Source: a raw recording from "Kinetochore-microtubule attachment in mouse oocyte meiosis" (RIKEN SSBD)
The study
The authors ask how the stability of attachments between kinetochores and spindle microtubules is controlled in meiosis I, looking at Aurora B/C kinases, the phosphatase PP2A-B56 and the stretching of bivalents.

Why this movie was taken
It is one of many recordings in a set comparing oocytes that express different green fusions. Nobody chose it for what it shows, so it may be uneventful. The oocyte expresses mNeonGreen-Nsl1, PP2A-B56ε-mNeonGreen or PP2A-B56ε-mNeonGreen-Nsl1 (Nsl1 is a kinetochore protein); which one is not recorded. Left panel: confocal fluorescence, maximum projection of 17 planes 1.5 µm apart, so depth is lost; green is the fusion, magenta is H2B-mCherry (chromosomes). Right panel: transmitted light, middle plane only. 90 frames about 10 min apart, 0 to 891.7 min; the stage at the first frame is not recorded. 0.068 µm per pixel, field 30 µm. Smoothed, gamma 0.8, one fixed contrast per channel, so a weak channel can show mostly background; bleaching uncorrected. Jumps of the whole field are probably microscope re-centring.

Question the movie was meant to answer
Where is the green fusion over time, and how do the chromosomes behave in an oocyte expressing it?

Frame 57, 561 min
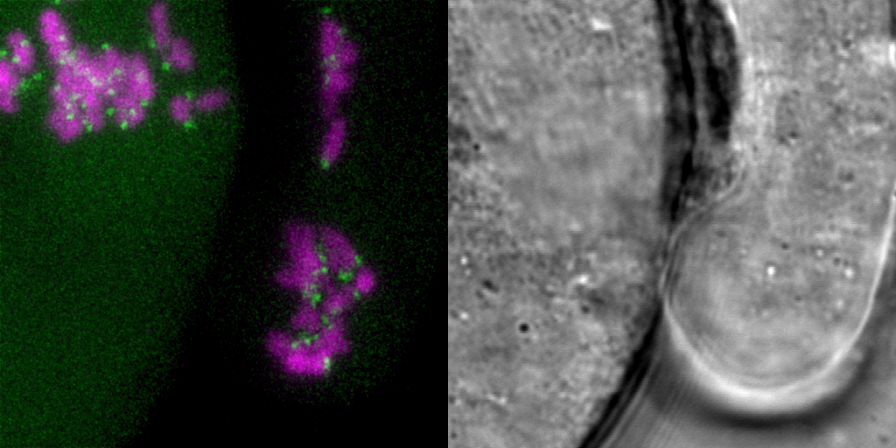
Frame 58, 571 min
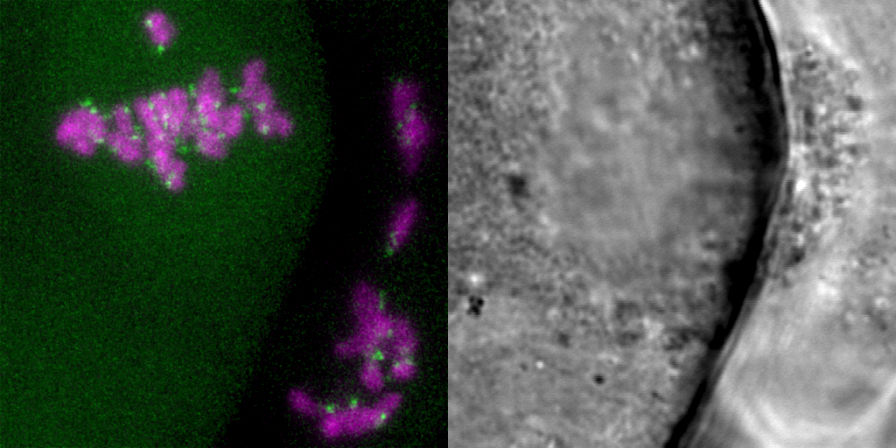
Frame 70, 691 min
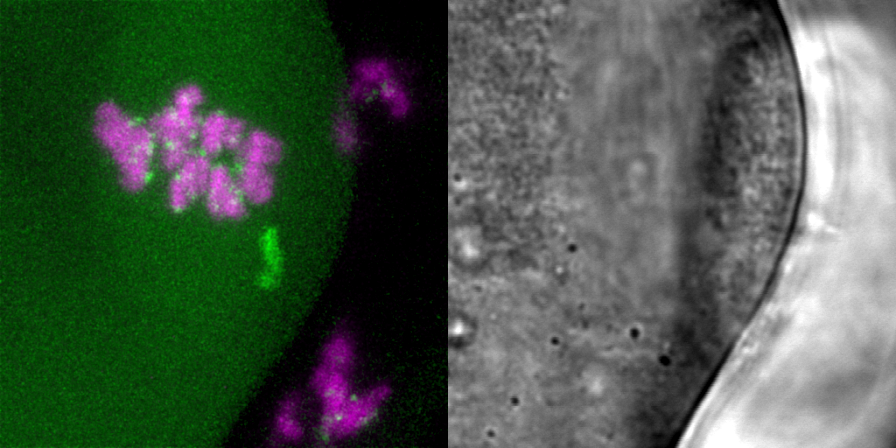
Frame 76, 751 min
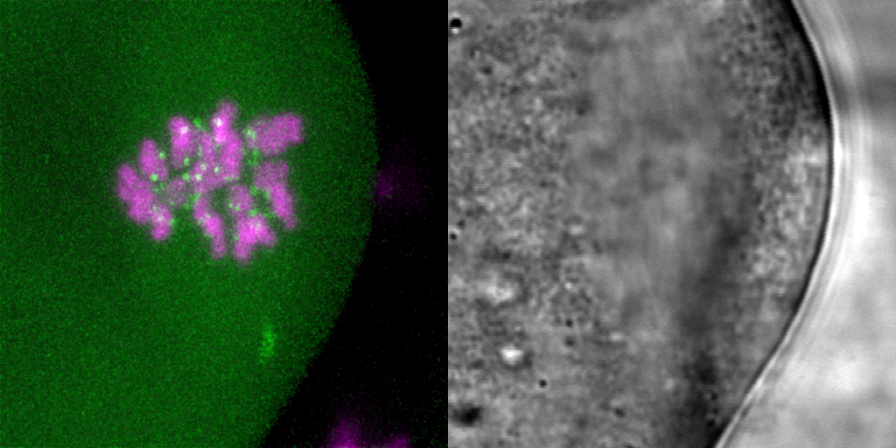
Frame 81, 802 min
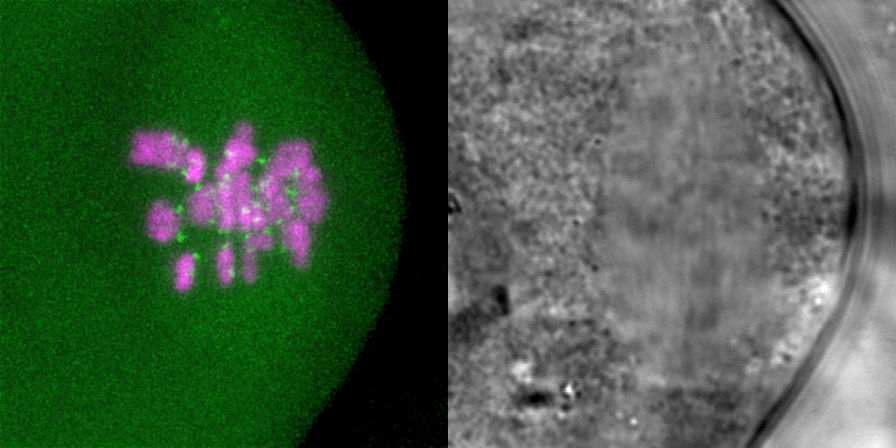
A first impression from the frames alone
Fusion-rich rod without H2B appears hours after anaphase. The frames show a slightly curved rod, 4-5 µm long and far brighter in the fusion than any meiosis II kinetochore. It is seen from about 641 min and nearly gone by 761 min, and it carries no H2B. In projection it lies inside the oocyte outline, a few micrometres from the surface, roughly parallel to the spindle axis. No midzone signal was seen at 441 min, the only frame showing both separating sets. The notes favour a midbody remnant drifting through the imaged depth, because it moves with the polar-body chromatin. Its apparent position within the cytoplasm also leaves open a resorbed midbody, a fusion condensate or a microtubule-bundle coat. A kinetochore protein or B56 concentrated there would be worth identifying.

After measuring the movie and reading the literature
Green-tagged protein marks leftover of egg's first division
The bright green rod beside the egg's chromosomes is most likely the midbody remnant left between the egg and its first polar body; all three other eggs examined also carry a bright green body at that boundary, though only two were caught forming it at the time of division.

When an oocyte casts off its first polar body, microtubules between the chromosome sets are squeezed into a midbody, whose remnant stays wedged between egg and polar body. The rod reported here is most likely that remnant, lit by the green fusion. What would prove it is missing: no midbody marker, z-stack, construct label or free-mNeonGreen control is available.

The rod is real. It brightens from frame 65, peaks at frames 73-74 and is almost gone by frame 77. It measures about 5.2 x 2 µm and carries no H2B. Its peak is about twice a typical meiosis II kinetochore and only slightly above the brightest, so the first reader overstated it.

Its motion points to the polar body. Over eight steps it follows polar-body chromatin (r = 0.99 in y, 0.95 in x) better than the meiosis II chromosomes (0.36, 0.77), although it drifts 2.4 µm from that chromatin in 80 min. Debris stuck to the polar body would move the same way.

The other movies carry the argument. All three (3 of 3) have a bright green body at the egg/polar-body boundary. In L12 green fibres between the separating sets collapse into one body, later a hollow ring and an edge-on bar. In L16 a 15 µm band condenses to about 7 µm. In L1 a body sits in the gap until the end.

Timing goes partly against this reading. Formation at division is seen in 2 of 4 oocytes. In the main movie and in L1 no early body is seen although the cleft or furrow was partly in view, and it appears hours later. Incomplete coverage in field and depth is the likelier reason, but this was not measured; late accumulation remains open.

Projection could not create the rod, but it could create its apparent place inside the egg, its rod shape (a ring seen edge-on) and, through limited depth, its appearance and disappearance.

Which protein part is responsible is untested. Kinetochore kinetics hint at an Nsl1-containing fusion here and B56ε alone in L12 and L1, with L16 unclear. B56 targeting would fit: B56 subunits occupy the anaphase central spindle in worm oocytes. The nearest paper opened shows a ring-shaped meiotic midbody and its remnant in mouse eggs, without B56 or Nsl1 in the passages read. The source paper could not be opened; its abstract concerns kinetochores only. What is left as new is the presence of this fusion set at that known structure, in four oocytes of unknown construct.

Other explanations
Late accumulation of fusion on an already formed midbody (about 20-25%, a modifier of the main reading): for, 2 of 4 oocytes show the body only hours after anaphase and it brightens over tens of minutes; against, 2 of 4 show it at once, and both late bodies come into view as field or depth shifts. No quantitative depth proxy was measured, so this stays open.

Fusion aggregate or condensate in oocyte cytoplasm (about 8%): for, projects inside the outline; against, moves with polar-body chromatin, and bodies at the same boundary in 3 of 3 other oocytes.

Extracellular debris or contaminating particle (about 6%): for, bright green specks do appear outside the cell in frames 69, 71, 72, 79, 83 and 85, and debris stuck to the polar body would also move with it; against, the specks are transient while the rod is stable for about 2 h.

Midbody resorbed into the oocyte (about 4%): needs depth; nearly constant distance to polar-body chromatin argues against it.

Passive trapping of any mNeonGreen protein: untested, no control in the set. Fibrous midzone signal in 1 of 4 movies (L12) argues for specific binding in that construct only.

Noise or display artefact: excluded by tracking over 12 frames.

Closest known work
Nearest opened: PMC10654508 (Jung 2023): mouse oocyte meiosis I midbody forms a MKLP1 ring with a cap; the remnant is sandwiched between egg and polar body and persists to metaphase II. Same place, ring shape and persistence; no B56 or Nsl1 in the passages read.

PMC7787666 (opened in passages): in C. elegans oocytes both B56 subunits and the PP2A scaffold concentrate on the central spindle in anaphase I. Same protein family and division; differs in species and isoform, scaffold signal is gone by late anaphase, no persistent remnant in the passages read.

What is left as new: a green B56ε- and/or Nsl1-containing fusion at the mouse oocyte midbody and its remnant, in 4 of 4 oocytes if the main rod is included, construct unknown in each.

PMC7108865 (opened): cites Bastos 2014 for KIF4A-PP2A-B56 at the anaphase central spindle; Bastos itself not found or opened.
PMC12357305 (opened): review; B56-binding motifs in KIF4A and RacGAP1.
PMC7072534 (opened): review of PP2A-B56 in mouse oocyte meiosis I; no midzone or midbody pool in the passages returned.
PMC13336412 (opened): MIS12 in oocytes; no Nsl1 midbody statement in the passages returned.
PMC10979585 (abstract only): KIFC3 goes from centromeres to midbody in mouse oocytes.

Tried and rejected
Noise, clipping or single-frame artefact: rejected, tracked over 12 frames.
Chromosome fragment: rejected, no H2B.
Attachment to the meiosis II spindle: disfavoured by motion, not excluded by the x correlation (0.77).
Concentrated green midzone in the main movie at frame 45: not found; the same script gives a textured midzone in L12 frame 31 (sd 13.5, maximum 81, against sd 4.1, maximum 27). Frame 45 is an earlier anaphase stage, so not a fair negative. L1 frame 85 is likewise untextured and likewise early.
Construct identity from kinetochore time course: suggestive only, conflicting in L16.
Depth as cause of the late appearance: not quantified; no z data.
Brightness between movies: not compared, each has its own contrast.

